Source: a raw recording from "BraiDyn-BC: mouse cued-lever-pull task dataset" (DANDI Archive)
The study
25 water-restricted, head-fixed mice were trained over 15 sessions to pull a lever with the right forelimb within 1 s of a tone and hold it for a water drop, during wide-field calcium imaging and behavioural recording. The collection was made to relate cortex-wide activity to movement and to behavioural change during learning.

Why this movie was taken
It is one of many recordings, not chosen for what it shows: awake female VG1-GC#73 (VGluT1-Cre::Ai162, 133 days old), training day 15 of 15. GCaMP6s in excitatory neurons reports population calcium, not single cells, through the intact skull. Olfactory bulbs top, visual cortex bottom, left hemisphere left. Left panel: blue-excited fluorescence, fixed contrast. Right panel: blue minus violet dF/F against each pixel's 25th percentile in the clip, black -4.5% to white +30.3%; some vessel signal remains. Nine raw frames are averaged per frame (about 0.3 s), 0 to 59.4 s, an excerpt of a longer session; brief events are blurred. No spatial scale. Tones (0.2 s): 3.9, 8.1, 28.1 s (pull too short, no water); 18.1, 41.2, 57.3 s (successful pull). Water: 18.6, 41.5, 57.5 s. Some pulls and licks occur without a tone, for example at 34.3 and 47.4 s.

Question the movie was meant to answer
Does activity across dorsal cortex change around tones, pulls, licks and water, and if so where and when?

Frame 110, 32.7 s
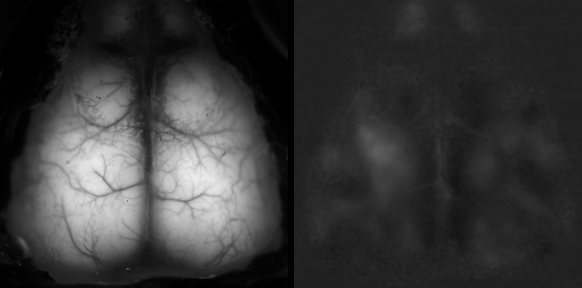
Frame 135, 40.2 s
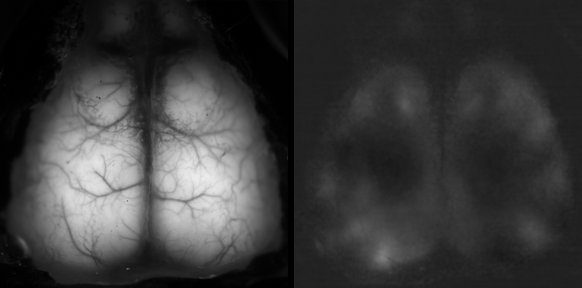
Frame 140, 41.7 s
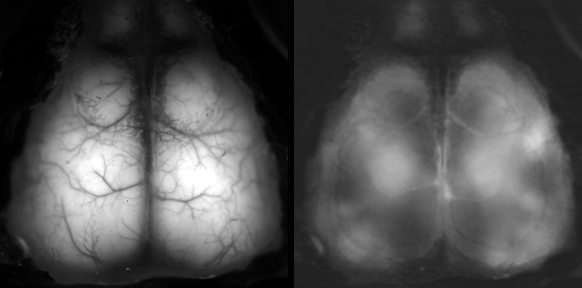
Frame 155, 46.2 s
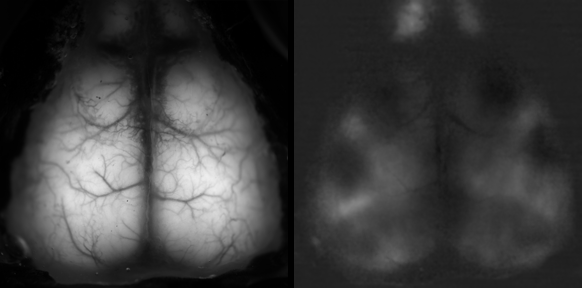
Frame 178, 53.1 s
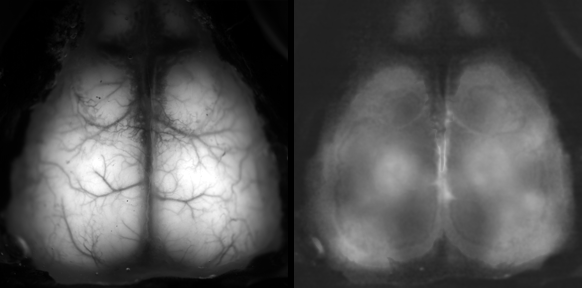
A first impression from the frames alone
The movement state looks like a spatial negative of the quiet frontal-barrel state, including two dim frontal ovals. Seen: when central somatosensory cortex is strongly active (42.3 and 44.1 s, also 21.9 and 59.4 s), a discrete dim oval stands out in medial frontal cortex on each side, along with the dim barrel ovals. These frontal ovals appear to occupy the sites that brighten with the barrel fields at 13.5 and 33.9 s, when central patches and bulbs are low. Earlier notes describe the dim barrel ovals but not their dim frontal partners. Inference: frontal whisker-related and barrel cortex may act as one unit that is excluded during body movement and licking and released in stillness, so two states may be opposite poles of one axis. Relative exclusion is the safer reading, because the ovals often stay above reference.

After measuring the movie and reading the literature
Frontal and barrel patches lag when cortex surges
In this mouse two small frontal patches and, in about half of the lever pulls, the two probable whisker-touch areas look dark because they brighten less than the cortex around them, not because they switch off.

Counted over this clip, the claim narrows: all four ovals were dim in 7 of 14 pulls and 4 of 10 lick bouts, the frontal pair alone in 12 of 14 and 9 of 10. At 59.4 s, one of the named frames, the barrel ovals were not dim. The cause, and whether these are whisker areas, could not be tested, because no whisker movement was available.

At the best frames the reader saw correctly. In 139-149 all four ovals lie below their surroundings in 11 of 11 frames. Drawn from 13.5 s alone, they were +3 to +4.4 points there and -2 to -3.6 points at 142-149, and shapes inside all four windows invert after gradients are removed (-0.54 to -0.71). The sign is kept in blue fluorescence for these frames, so violet subtraction deepens the dimming without creating it.

'Negative' is relative. Frontal signal is about as high in the bout as in the bright frames, and barrel signal is higher. Raw activity in both areas follows the central patch positively in 6 of 6 movies. They rise less than their neighbours. Nor is such lagging peculiar to them: many distant positions show equally negative local contrast, and scatter from a bright neighbour may contribute.

The firmest result is that frontal and barrel ovals vary together, r 0.66 to 0.86 in 6 of 6 movies from four mice, stronger than 96% or more of random distant bilateral pairs in each. Against it, the coupling nearly vanishes in two mice in low-central frames once the cortex-wide mean is removed. By position this is probably whisker-related cortex: an inference.

Opposite poles of one axis are not supported. Frontal contrast opposes central activity here and in 3 of 5 other movies, one marginally, but not in rest or mouse 125. Held-out frontal overlap in the same mouse was mixed. The template explains 10-15% of variance in its other sessions. Joint peaks do not avoid pulls in 4 of 4 pull movies.

Nearest known, opened: bilateral barrel-motor co-activity in spontaneous cortex. The source paper reports secondary motor cortex returning quickly to baseline while limb somatosensory cortex stays above, part of the same contrast. What is left is a modest new case: that known unit seen as a relative dim imprint in some pulling and licking bouts. Nine-frame averaging, a clip-specific baseline and a one-minute excerpt limit timing, absolute sign and frequency. The dataset's face video would be the next test.

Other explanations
1. Opposite states on one axis, with active exclusion in movement and release in stillness. For: -0.7 template correlation, rho=-0.83 with load. Against: raw activity rises in 6 of 6; frontal-central contrast is 0.05 in rest and +0.03 in mouse 125; mean-removed barrel against central is clearly negative in only 2 of 6 (rest, 125); template variance 31% here but 10% and 15% in two other sessions of this mouse; joint peaks are not significantly farther from or nearer to pulls than chance in 4 of 4 pull movies (main 0.65 vs 0.62 s). About 8%.
2. Geometry, scattered light and baseline: a very bright neighbour makes negative local contrast, and global-mean removal makes negatives. For: distant brain positions have median r=-0.39, and the ovals sit at the 38th-44th percentile, so their dimming is not special; barrel contrast using lateral-only rings correlates just 0.05/-0.24 with central. Against: frontal contrast using lateral-only rings still correlates -0.68/-0.61; the local shapes invert after plane removal. Likely contributes to the barrel dimming; about 12% as the main cause of the dimming.
3. Vessel or violet-subtraction artefact. For: inferred violet adds 0.6-1.7 points and vessels border the frontal ovals. Against: sign kept in blue, bilateral, other mice. About 5%.
4. Whisking or other face movement drives the bright events. Compatible with the best explanation; untestable here.

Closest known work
Nearest: PMC5328594 (opened, passages): the spike-triggered map of a barrel-cortex neuron shows the barrel and motor cortices of both hemispheres active together in spontaneous activity, described there as a consensus network matching earlier work. Same: bilateral barrel-motor unit. Differs, and left as new: it appears as a relative dim imprint in some pull and lick bouts of a lever task.
PMC8285666 (opened, passages): in a whisker task the stimulus excites wS1, wS2, wM1 and wM2 while orofacial cortex is transiently suppressed. Same: whisker frontal-barrel pair set against another body representation. Differs: sensory-evoked, with the other representation suppressed.
PMC5196025 (not opened, abstract only): wM1 is a frontal region densely innervated by wS1; its stimulation evokes whisking. Supports the identity by position only.
PMC10120783 (opened, passages): in locomotion, S1 nodes show the largest steady-walk activation and anterior M2 connectivity behaves differently from other areas. No frontal-barrel pair in those passages.
PMC9671502 (opened, passages): wide-field before self-initiated lever pulls; limb cortex most informative. No frontal-barrel pattern in those passages.
PMC10645427 (opened, passages): facial-nerve spiking linked to PTA, RSP and M2. Related, not the same.

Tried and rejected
Display saturation as a cause. Violet subtraction as sole cause. The first brain mask split the hemispheres, so PCA maps of a check are one-sided for several movies and not used; masks were remade. Smoothed difference-of-Gaussian minima misplace the frontal dim centre because the central hot spot pulls them; plane-detrended local correlation was used instead. Joint peaks avoid lever pulls: no effect. Held-out overlap in the same mouse, top central frames against the main 45-47 template: barrel inverted in both sessions (-0.65 to -0.79), frontal mixed (rest -0.57/-0.11; day 2 +0.07/-0.36), so frontal inversion does not hold up reliably. In other mice ROIs were placed by scaling brain outlines, so position error may weaken negatives. Searches by remembered titles did not return those papers, so earlier reports of alternating cortical modules could not be read.
Could the display or excerpt have made it? Averaging nine frames blurs brief events and may merge a quick early response with later dimming; order within 0.3 s is untested. The 25th-percentile baseline sets absolute sign, so 'above reference' is relative to this clip; changes from pre-bout level do not rely on it. Single-plane light scatter through skull could pull ring values up. One minute per session cannot show how common the states are.

